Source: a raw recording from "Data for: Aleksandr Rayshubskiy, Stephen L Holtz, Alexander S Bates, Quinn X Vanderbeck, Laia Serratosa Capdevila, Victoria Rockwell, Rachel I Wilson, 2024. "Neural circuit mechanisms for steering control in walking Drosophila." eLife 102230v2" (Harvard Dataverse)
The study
The authors investigate neural circuits that control steering in walking Drosophila. This part of the deposit holds two-photon volumetric imaging of the central complex: 177 trials from four experimental and four control flies.

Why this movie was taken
It is one of many trials, not chosen for what it shows. File labels suggest GCaMP6f (calcium indicator) in E-PG compass neurons and the ATP-gated channel P2X2 in P-EN1 neurons, so that puffs (presumably ATP) would activate P-EN1; controls lack the P-EN1 driver. All this is inferred. The fly is probably tethered on a ball; walking is not shown. Top: green is channel 1 (inferred GCaMP6f), magenta the red detector (source unknown). Bottom: green dF/F of the same field, black-red-yellow-white for 0 to 1.6; F is each pixel's 20th percentile. 250 frames, 0.2421 s each, 0 to 60.5 s. Inferred puffs at 12.8, 27.5 and 47.8 s. Each frame averages 3 volumes of 16 planes, so depths overlap; images are smoothed and not motion-corrected, so brain movement can change dF/F. Neuropil, orientation and scale are not given.

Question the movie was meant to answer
Does the green signal change over the trial, where, and is any change related in time to the puffs?

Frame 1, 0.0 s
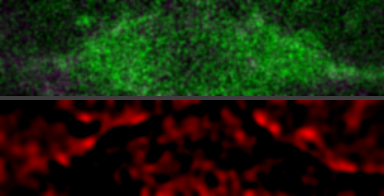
The system is the fly's head-direction network, seen here through the processes of E-PG compass neurons, assuming the inferred GCaMP6f labelling. In other work, E-PG dendrites tile the ring-like ellipsoid body and their axons reach the protocerebral bridge and gall. Recurrent excitation and broad inhibition confine activity to one "bump", whose position encodes heading. P-EN1 neurons receive E-PG input in the bridge and project back to the ellipsoid body with an offset, so when the fly turns, stronger P-EN1 drive on one side pushes the bump around the ring. If P-EN1 here carry P2X2, ATP should open that cation channel and depolarise them without a real turn, testing whether the compass can be moved artificially and, presumably, whether the fly then steers to correct it.

At this pre-puff baseline, E-PG processes fill a broad arched neuropil, with stronger signal in two flanks than between them; that could reflect denser arbors as much as activity. No compact bump stands out: dF/F is low and patchy inside. The highest values instead trace the outer edges of both flanks, which suggests the brain sits slightly displaced from its usual position rather than that calcium is rising in those neurites.

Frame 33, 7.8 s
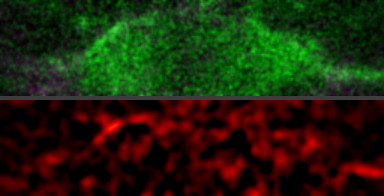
The compass network is still running without inferred P-EN1 stimulation, so any change here is spontaneous. The E-PG arbor shows no stable, travelling bump: between about 2.7 and 5.6 s its dF/F is weak and scattered. At 5.8 s E-PG processes at the base rise within one frame, from the midline toward the flank beside the lateral process, and stay raised to about 6.6 s; raw fluorescence there climbs by roughly 30 to 50%. The outer margins are still quiet at that point, and the arbor has barely moved, so a brief E-PG calcium increase is the likelier reading. It could be a weak bump passing through the base, partly beyond the cropped edge.

At 6.6 s the brain then shifts away from the base, and the outer margins of both flanks and a lateral process light up together. A bump confined by inhibition should favour one sector of the ring, not outline both flanks at once, so these rims report displacement, perhaps as the fly moves. They fade by 7.8 s, leaving a weaker line on one flank and part of the process. The basal signal declines over the same second, so its end is harder to read than its start.

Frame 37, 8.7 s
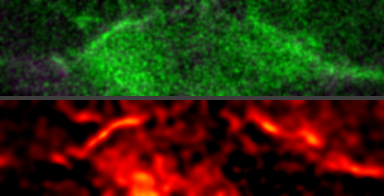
The E-PG arbor now shows its clearest real activity so far, still about 4 s before the first inferred puff, so P-EN1 stimulation cannot explain it. After a quiet stretch at 8.0 to 8.3 s, dF/F rises within about one frame at the base of the flank away from the long lateral process and on to the midline. It stays high at 8.7 s, and raw fluorescence there is about 40 to 50% brighter than in quiet frames, while the opposite flank's interior stays low.

A broad, one-sided rise is what a bump would produce: E-PG neurons sharing a heading sustain one another, in other work largely through their loop with P-EN neurons (PMC5440168), while inhibition holds the rest down. GCaMP6f is fast enough for this onset, and a spontaneous turn could trigger it, but walking is not shown.

Movement is a weaker rival. Thin outlines of both flanks and the lateral process strengthen over the same two frames, as at 6.6 s, so the brain did shift again. The outline hardly moves as the patch first appears, however, and a sideways shift of this size should alter the flank's interior by only a few percent. A depth change could still contribute.

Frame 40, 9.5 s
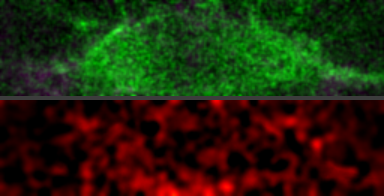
The E-PG compass network weakens to a low basal band within about 0.8 s, still more than 3 s before the first inferred puff. The one-sided rise fades first in the flank's interior, by 9.2 s, while E-PG processes along the base, now nearer the midline, stay modestly active at 9.2 to 9.5 s. The rims of both flanks and the lateral process fade over the same frames, as the brain settles back.

That shared timing does not make the patch a movement effect. The basal band outlasts the settling, the patch had already appeared with hardly any shift of the outline, and its brightening was far larger than such a shift should give. GCaMP6f can decay this fast, so falling E-PG firing fits the decline, with the strongest activity sliding along the base toward the midline. A small depth change may add to it. The band is weak, so I would call it a fading bump only tentatively.

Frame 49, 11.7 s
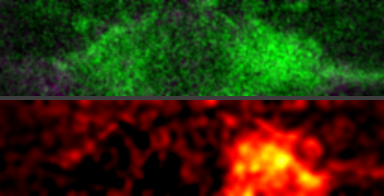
The E-PG network now shows a strong activity bump, about 1 s before the first inferred puff, so if that timing is right, the compass is moving by itself. By 11.7 s the flank beside the long lateral process brightens throughout its interior, with dF/F reaching roughly 1, while the opposite flank's interior goes dark. The rise takes no more than 0.5 s. Local recurrent excitation with inhibition elsewhere would produce this contrast.

Displacement explains it poorly: the arbor's outline barely shifts, and the thin rims at 10.7 to 11.2 s came without this interior rise. A small depth change may still contribute.

The basal activity led into it. It strengthened again at about 10.0 s at the base of the opposite flank, as strongly as at 8.7 s and this time without rims. It then moved across the midline, peaking there at 10.9 s and edging toward this flank at 11.2 s. A bump therefore probably travelled along the base, partly beyond the cropped edge. A spontaneous turn, with natural P-EN1 drive, could have moved it, but walking is not shown.

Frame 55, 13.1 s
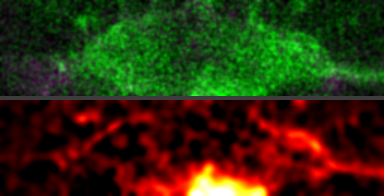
The E-PG bump moves from the flank to the arbor's base, and the move starts before the inferred puff at 12.8 s. Flank activity peaks at 11.9 s, then fades over about 1 s, partly at the pace of GCaMP6f decay. A basal focus stands out at 12.1 s, weakens at 12.4 s, then extends toward the midline by 12.6 to 12.9 s. This handover between neighbouring regions supports a bump pushed around the compass, probably by natural P-EN1 input or another spontaneous drive.

At 13.1 s, about 0.3 s after the puff, the basal E-PG processes brighten sharply, with dF/F near the top of the scale, while the flank interior falls nearly to background. P-EN1 neurons opened by ATP could excite E-PG cells there, with inhibition suppressing the old site. The pre-existing drift could equally have carried the bump there, and the focus is cut by the field edge. The faint rims suggest slight displacement, too little to explain this broad focus. Later puffs must test the link.

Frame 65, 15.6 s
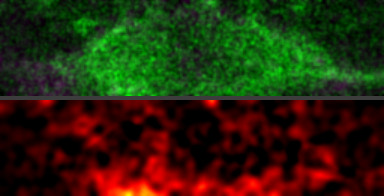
The E-PG network holds strong activity at the arbor's base for about 2 s after the inferred puff, then appears to shift it. By 13.6 s the active zone spreads along the base toward the flank away from the lateral process. It retracts by 14.3 s to the midline and the side nearer that process, then weakens through 15.1 s. Such persistence outlasts GCaMP6f decay from a single burst, so E-PG cells probably keep firing, sustained by recurrent excitation, ATP-driven P-EN1 input, or both.

By 15.6 s the midline focus has collapsed and the base of the opposite flank brightens, with its raw fluorescence also rising. Inhibition and offset P-EN1 input could transfer a bump this quickly. The margin beside the lateral process strengthens until about 14.3 s and disappears with the old focus. The opposite margin fades meanwhile and the outline ends up close to its usual position, so sustained displacement does not fit. This margin more probably carries labelled neurites of the same active E-PG cells, rising and falling with their calcium. The back-and-forth spread shows no steady rotation clearly attributable to the puff.

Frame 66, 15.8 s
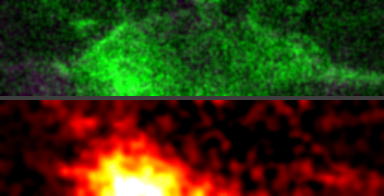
The E-PG network commits to the new site: within one frame, about 3 s after the inferred puff, the modest focus at the base of the flank away from the lateral process becomes as strong as the midline peak it replaces. Its dF/F saturates at the field edge and grades outward through the lower flank, while the opposite flank's interior and the old midline site stay low. Mutual excitation among neighbouring E-PG cells, with broad inhibition of the rest, would give this winner-take-all look, and GCaMP6f can rise this fast.

Brain movement explains little of the switch, because raw fluorescence rises strongly across a broad interior patch while the arbor's outline stays in place. A depth change could still add to it, since the opposite flank dims.

The delay makes a direct P-EN1 response to ATP uncertain. Lingering ATP, a corrective turn or a spontaneous one could each have moved the bump.

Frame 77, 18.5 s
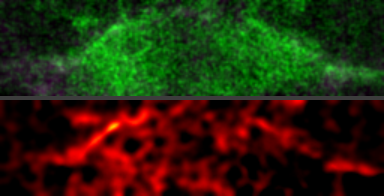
The E-PG bump holds at the base of the flank away from the lateral process for about 1.5 s, then dies away to a weak remnant. Activity stays near the top of the dF/F scale from 15.8 to 17.3 s and spreads farther up the flank by 16.3 to 16.8 s, which probably reflects sustained firing and recruitment of neighbouring E-PG processes. It starts to fall at 17.5 s and by 18.0 s is a weak basal band extending toward the midline. That roughly 1 s decline fits falling E-PG firing, smoothed by GCaMP6f decay.

The outline stays nearly in place throughout the bump, and the flank's upper margin brightens and dims with the interior, which strengthens the calcium reading. By 18.5 s the brain does shift, and thin rims and the lateral process dominate.

The bump may have left through the cropped base, or weakened overall; in other work its amplitude grows with turning speed (PMC5440168), so a fly that stopped turning could look like this. Ending about 5 s after the inferred puff, this episode cannot be tied securely to P-EN1 stimulation.

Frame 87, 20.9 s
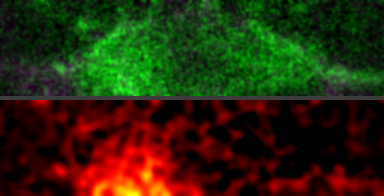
The E-PG network rebuilds its bump at the midline of the arbor's base and carries it into the flank away from the lateral process, about 8 s after the inferred puff and well before the next. A weak midline focus at 19.0 to 19.2 s spreads into a faint band at 19.7 s, then strengthens by 20.2 s. It extends toward the flank at 20.4 s, and by 20.9 s the flank's base dominates in both dF/F and raw fluorescence, while the midline and opposite flank are low.

This stepwise handover suits recurrent excitation re-forming a bump, with natural P-EN1 input probably shifting it. It repeats the route seen at about 15.6 s without a nearby puff, which weakens a specific ATP explanation for that earlier shift.

Rims peak at 20.4 s and vanish as the flank lights up, so brain settling may contribute, though the midline rise preceded that settling.

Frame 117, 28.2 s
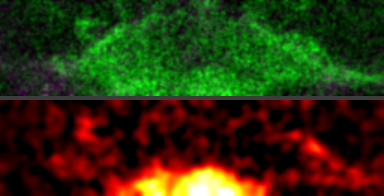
The E-PG network re-forms a bump just before the second inferred puff, and that bump jumps to the midline base at the puff. Weak activity lingers in the flank away from the lateral process after 20.9 s and fades to flicker by 26.0 s. At 26.3 s that flank's base lights up within one frame; by 26.5 s the bump fills its interior, with raw fluorescence up by more than half and the outline barely shifted. It then fades through 27.0 to 27.5 s. This ignition comes about 1 s before the puff at 27.5 s, so spontaneous recurrent drive, not ATP, explains it.

At 27.7 s activity appears along the base, and by 28.0 to 28.2 s E-PG processes there are saturated in dF/F, in a large midline focus joined to a smaller one toward that flank, whose interior has dimmed. ATP-opened P-EN1 neurons could excite E-PG cells at their target sectors while inhibition quenches the earlier site; in other work, activating P-EN neurons evokes calcium rises in E-PG cells (PMC5440168).

The first puff also ended with strong basal activity, though the bump came from the opposite flank. Convergence from different starts strengthens the puff link. The outline does not shift at the puff, so the faint rise beside the lateral process, also seen after the first puff, probably comes from neurites of the same active cells.

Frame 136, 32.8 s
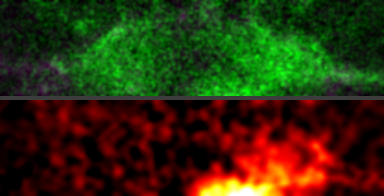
The E-PG network lets its puff-associated activity run down at the midline base over about 2 s, then moves its bump twice in quick succession. The midline focus is saturated at 28.9 s. The brain briefly drops toward the cropped base at 29.2 s, which hides part of it, but strong activity is still there at 29.9 to 30.1 s, now leaning toward the lateral process, and a remnant lasts to 31.3 s. That run outlasts GCaMP6f decay after a brief burst, so E-PG firing probably continues, through recurrence or lingering P-EN1 drive.

By 31.8 s activity spreads along the base from the midline to the flank away from the lateral process, and by 32.1 to 32.3 s E-PG processes at that flank's base dominate. They nearly fall silent at 32.6 s, and by 32.8 s activity is strong from the midline base into the opposite flank. Raw fluorescence follows both changes. The first move runs visibly along the base; whether the second crossed the midline or passed through the cropped base is unresolved.

The outline is close to rest during both switches, which favours calcium. As after the first puff, midline activity gives way to the same flank, but the delay is longer and the rapid return to the other flank is new. A turn, corrective or spontaneous, is possible; direct ATP-driven rotation seems unlikely this late.

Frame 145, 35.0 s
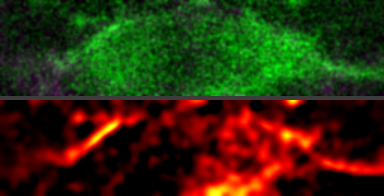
The E-PG bump moves from the midline base into the flank beside the lateral process, more than 5 s after the inferred puff, so a lasting P-EN1 response to ATP is unlikely to be the direct cause. The basal focus is saturated at 32.8 s. By 33.0 s E-PG processes through the flank's interior are active and their raw fluorescence rises, and by 33.5 s the flank carries most of the activity. With little displacement in these frames, this supports a real transfer through neighbouring E-PG cells, the reverse of the route before the first puff. Natural P-EN1 input during a turn is a plausible driver.

The later steps are less certain. At 34.0 to 34.5 s the whole arbor shifts toward the cropped base, so the bright spot low in the flank and the loss of midline signal partly reflect brain movement. By 35.0 s the brain has moved back the other way, rims reappear, and a weaker midline focus returns. The bump may have retreated there, or tissue hidden by the crop may have come back into view. The flank's overall decline still suggests weakening E-PG activity.

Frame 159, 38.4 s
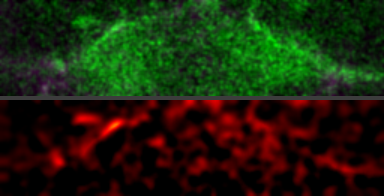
The E-PG network lets its bump die down between about 8 and 11 s after the inferred second puff, without moving it to a new strong site. The basal focus near the midline is already weaker and narrower at 35.5 s, although both flank rims stay strong or strengthen. This mismatch suggests that E-PG firing is falling, with GCaMP6f decay smoothing the decline, rather than the brain simply settling. By 36.2 s the focus and most of the rim signal are gone.

Weak activity persists in the flank beside the lateral process until about 38.2 s, leaning from its interior toward the arbor's crown, while the base goes dark. It stays above the quiet level even when the brain's small shifts are allowed for, so it is probably a faint residual bump spread over many E-PG processes, drifting slowly up that flank. The rim returning on the opposite flank at 37.9 s still reports displacement. By 38.4 s the residual signal is close to flicker.

In other work, bump amplitude grows with turning speed (PMC5440168), so a fly that stopped turning could produce this fading; a stronger bump hidden beyond the cropped base is another possibility.

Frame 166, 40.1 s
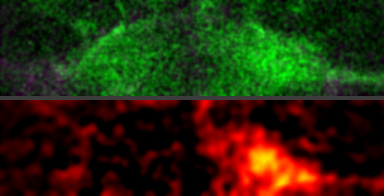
The E-PG network re-forms a strong bump inside the flank beside the lateral process, about 12.5 s after the inferred second puff and nearly 8 s before the next. Lasting ATP drive through P-EN1 is therefore an unlikely direct cause. Activity stays low and scattered through 39.6 s. A weak patch gathers in this flank at 39.8 s, and by 40.1 s its E-PG processes reach a dF/F above 1, with raw fluorescence clearly brighter, while the midline and opposite flank stay low. Such a jump within one frame suits recurrent excitation amplifying a small local lead while inhibition holds other sectors down.

The opposite flank's rim flickers until 39.4 s but is nearly gone when the bump ignites, so displacement explains little of this broad interior rise.

Unlike at 33.0 s, no focus crosses from the base first. The bump may have strengthened in place, perhaps as the fly began walking, or entered from tissue beyond the crop. This recovery shows that the silent spell was reversible, not lost signal.

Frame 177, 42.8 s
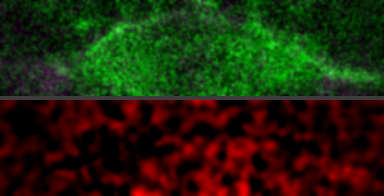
The E-PG network keeps its bump on the flank beside the lateral process for about 2 s, at falling strength, then lets it fade 5 s before the next inferred puff. By 40.6 s the strongest activity sits at that flank's base, reaching to the midline, while the interior has dropped. By 41.1 s moderate dF/F is back in the interior, so the bump wavered rather than moved on; activity cut off by the crop, or a small tilt, could add to this.

Activity then weakens and leans toward the crown by 41.8 s, and partly recovers in the same flank at 42.1 to 42.3 s. A single burst followed by GCaMP6f decay would not rise again, so E-PG cells probably kept firing through recurrent excitation. The lower opposite flank stays dark throughout, and the midline base goes dark again after 41 s, consistent with inhibition; both fill in faintly at 42.8 s as the bump falls to near flicker. With little rim signal, displacement explains little of this. Such waxing and waning without a puff is the background any third-puff response must exceed.

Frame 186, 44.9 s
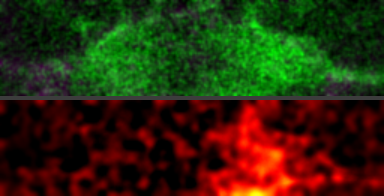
The E-PG network briefly activates one side of its base, goes quiet, then rebuilds a strong bump that climbs into the flank beside the lateral process, about 3 s before the next inferred puff. At 43.0 s a focus appears at the opposite flank's base and reaches the midline. It comes a frame before the rims and lateral process rise at 43.3 s, and the outline has hardly moved, so brief E-PG firing is likelier than displacement. It fades by 43.5 s and is near flicker at 43.7 s.

By 44.2 s E-PG processes between the midline base and the flank beside the lateral process are strongly active. By 44.7 s the activity has moved largely off the midline and up that flank, and by 44.9 s it reaches the upper margin, with raw fluorescence brighter and the opposite flank low. The weak rims make this broad rise probably calcium.

This repeats the base-to-flank route of 33.0 s, again without a recent puff, so spontaneous drive, perhaps natural P-EN1 input during a turn, is likelier than ATP. Whether the bump crossed the midline or passed beyond the crop during the quiet moment is unresolved.

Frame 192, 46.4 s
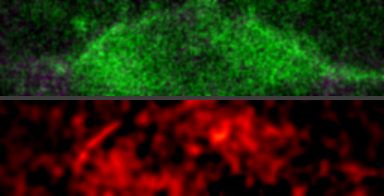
The E-PG bump travels up the flank beside the lateral process and then over the arbor's crown, more than 1 s before the third inferred puff, so P-EN1 stimulation cannot explain it. The hot base seen at 44.9 s weakens by 45.4 s and is mostly dark by 45.7 s, when E-PG processes along the upper flank carry the activity. At 45.9 s a compact focus briefly strengthens high on the flank's inner side, and by 46.4 s a weaker remnant lies nearer the upper midline. Because a new focus strengthens while the base falls, this is more than GCaMP6f decay: neighbouring E-PG cells are probably recruited in turn, perhaps by natural P-EN1 input during a turn.

By 46.4 s the opposite flank brightens diffusely, with raw fluorescence in its interior up by about 20%. The bump is probably crossing over the crown, a route besides the base and hidden tissue I considered earlier. That flank's rim also sharpens, so the brain is shifting a little, but such a shift should change the interior by only a few percent. The activity is also weakening as it goes, so the crossing is fainter than the climb.

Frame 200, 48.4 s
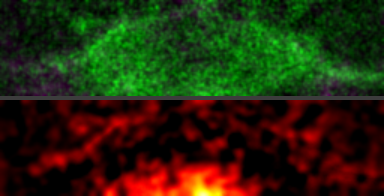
The E-PG network carries its weakening bump over the crown and down the opposite flank, then lights up at the midline base just after the third inferred puff at 47.8 s. Faint activity near the crown persists to about 47.2 s while the flank away from the lateral process gains, becoming the most active sector by 47.4 to 47.9 s, with raw fluorescence in its interior about 20% above quiet frames. Rims at 46.7 to 47.4 s show that the brain also shifts, but by too little to brighten that interior so much. The bump has thus swept roughly half the ring in about 3 s, the smooth rotation expected when P-EN1 input turns the compass during a real turn, though walking is not shown.

At 48.1 s only a modest patch remains, low in that flank. By 48.4 s, about 0.6 s after the puff, E-PG processes are strongly active at the midline and toward that flank, with raw fluorescence brighter too and the outline close to rest. The rotation was already heading toward the base, so some of this arrival could be its continuation, but the signal grows several-fold in one frame. All three puffs have now ended at this site, from different prior states, which strengthens the case that ATP-opened P-EN1 neurons excite E-PG cells there. Midline foci also arose spontaneously, so controls are needed.

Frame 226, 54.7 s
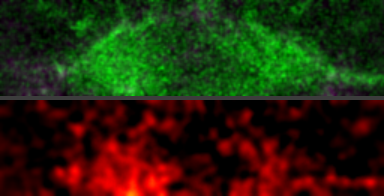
The E-PG network concentrates its post-puff activity at the midline base, lets it run down, and later becomes active in the flank away from the lateral process. At 49.3 s, about 1.5 s after the inferred puff, the basal focus is compact and saturated, with raw fluorescence clearly brighter, while the side patch has weakened. That sharpening suits E-PG cells exciting close neighbours and inhibiting others, probably with ATP-driven P-EN1 input. By 50.5 s only a weak basal band remains; it flares once at 52.0 s, and dF/F is near flicker by 52.5 s. The midline activity stays above half its peak for about 2 s, much as after the first two puffs, which adds to the puff link.

From 54.4 to 54.7 s, E-PG processes through that flank brighten in both dF/F and raw fluorescence. The opposite flank's base starts to rise at 54.7 s as well, while the outline stays near rest, so displacement explains little. All three puffs are followed by activity here, but after roughly 3, 4.5 and 7 s. With such variable delays and a silent gap, spontaneous re-formation is likelier than direct ATP drive.

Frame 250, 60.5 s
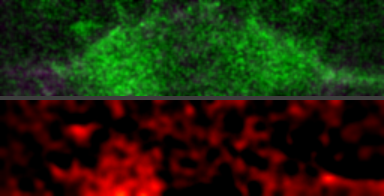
The E-PG network spends the last 6 s at low strength, with weak, short-lived activity that changes sides, then begins to rebuild in the flank away from the lateral process as the trial ends. The activity seen there at 54.7 s passes within a frame to the midline base and the base of the opposite flank, at 54.9 to 55.4 s, then fades. At 56.1 to 56.4 s the first flank rises again, with its raw fluorescence up by about a third, just before the brain jolts toward the base at 56.6 s and outlines the arbor. Moderate dF/F in both flanks at 57.6 s is too diffuse for a confined bump, and little remains at 58.6 to 59.5 s. A network whose recurrent drive is near its threshold could hop and fade like this.

By 60.5 s, E-PG processes at that flank's base rise again, with raw fluorescence brighter and the midline base dark. The root of the lateral process also strengthens, so movement may contribute. Nearly 13 s after the last inferred puff, spontaneous recurrent drive is likelier than ATP.

Across the trial, the most consistent puff-related change is strong midline basal activity within about 1 s of each puff, plausibly through P-EN1. Later shifts vary and resemble spontaneous ones.

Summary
The system appears to be the fly's compass: E-PG neurons in which recurrent excitation, in other work largely a loop with P-EN neurons (PMC5440168), and broad inhibition normally confine activity to one bump encoding heading, with P-EN1 neurons shifting it during turns. Before any inferred puff, weak E-PG activity came and went at the base (5.8 to 6.6 s, 8.5 to 10.9 s), a strong flank bump formed at 11.7 s, and it was moving to the base by 12.1 s. Brain displacement added rims but explains little of the interior signal. Strong midline basal activity followed the puffs, peaking at about 13.6, 28.2 and 48.9 s and staying above half its peak for about 2 s each time. Between puffs the network waxed, waned and re-formed: activity filled the flank away from the lateral process at 15.8 to 17.3, 20.9 and 26.3 to 27.0 s, and the opposite flank at 33.0, 40.1 and 44.7 to 45.9 s. From 44.2 to 47.9 s the bump, weakening, swept from the base up one flank, over the crown and down the other. Activity was weak at 23.3 to 25.8 s and nearly absent at about 38.4 to 39.6 s. The trial ended with weak, side-changing activity and a modest rise at the first flank's base.

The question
Largely answered for timing, less so for mechanism. The green signal clearly changes, mainly at the base and in the two flanks, with raw fluorescence and dF/F rising together. Midline basal activity appears within about 1 s of each inferred puff, from different prior states and without a brain shift at the puff. Averaged over that site, dF/F exceeds 1 only in the 2 s or so after puffs. In three other trials from two other flies with the P-EN1 driver, all 13 puffs were likewise followed by a local rise at the base. Two control trials without the driver (18 puffs) showed no local puff-locked rise beyond chance. This supports a P-EN1-dependent response. A basal focus was already forming at 12.1 to 12.9 s, however, and strong changes elsewhere arose without a puff (11.7, 26.3, 32.8, 40.1, 44.2 s). Three puffs here, only two control trials, the cropped base, inferred labels and unseen walking still limit the causal claim.

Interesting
1. Activity converged on the midline base after all three puffs, for about 2 s each time. ATP may open P-EN1 neurons that feed a fixed compass sector; in other work, activating P-EN neurons excites E-PG cells (PMC5440168). Confidence is high for the pattern, moderate for the mechanism. Moving the pipette to another bridge glomerulus should move the site; vehicle puffs should not reproduce it.

2. The bump swept about half the ring in roughly 3 s, over the crown, before the third puff (44.2 to 47.9 s). This looks like the smooth rotation expected during a real turn, unlike the abrupt jump to the base at the puff. Confidence is moderate about the path, because the bump weakened on the way, and low about turning. Ball tracking with the whole ring in view would test this.

3. Activity reached the flank away from the lateral process after every puff, at about 3, 4.5 and 7 s. This could reflect corrective turning or delayed network relaxation, but it also occurred spontaneously, once about 1 s before a puff (26.3 s), so confidence is low. Aligning bump position to fly rotation across many puffs and sham times would separate these.

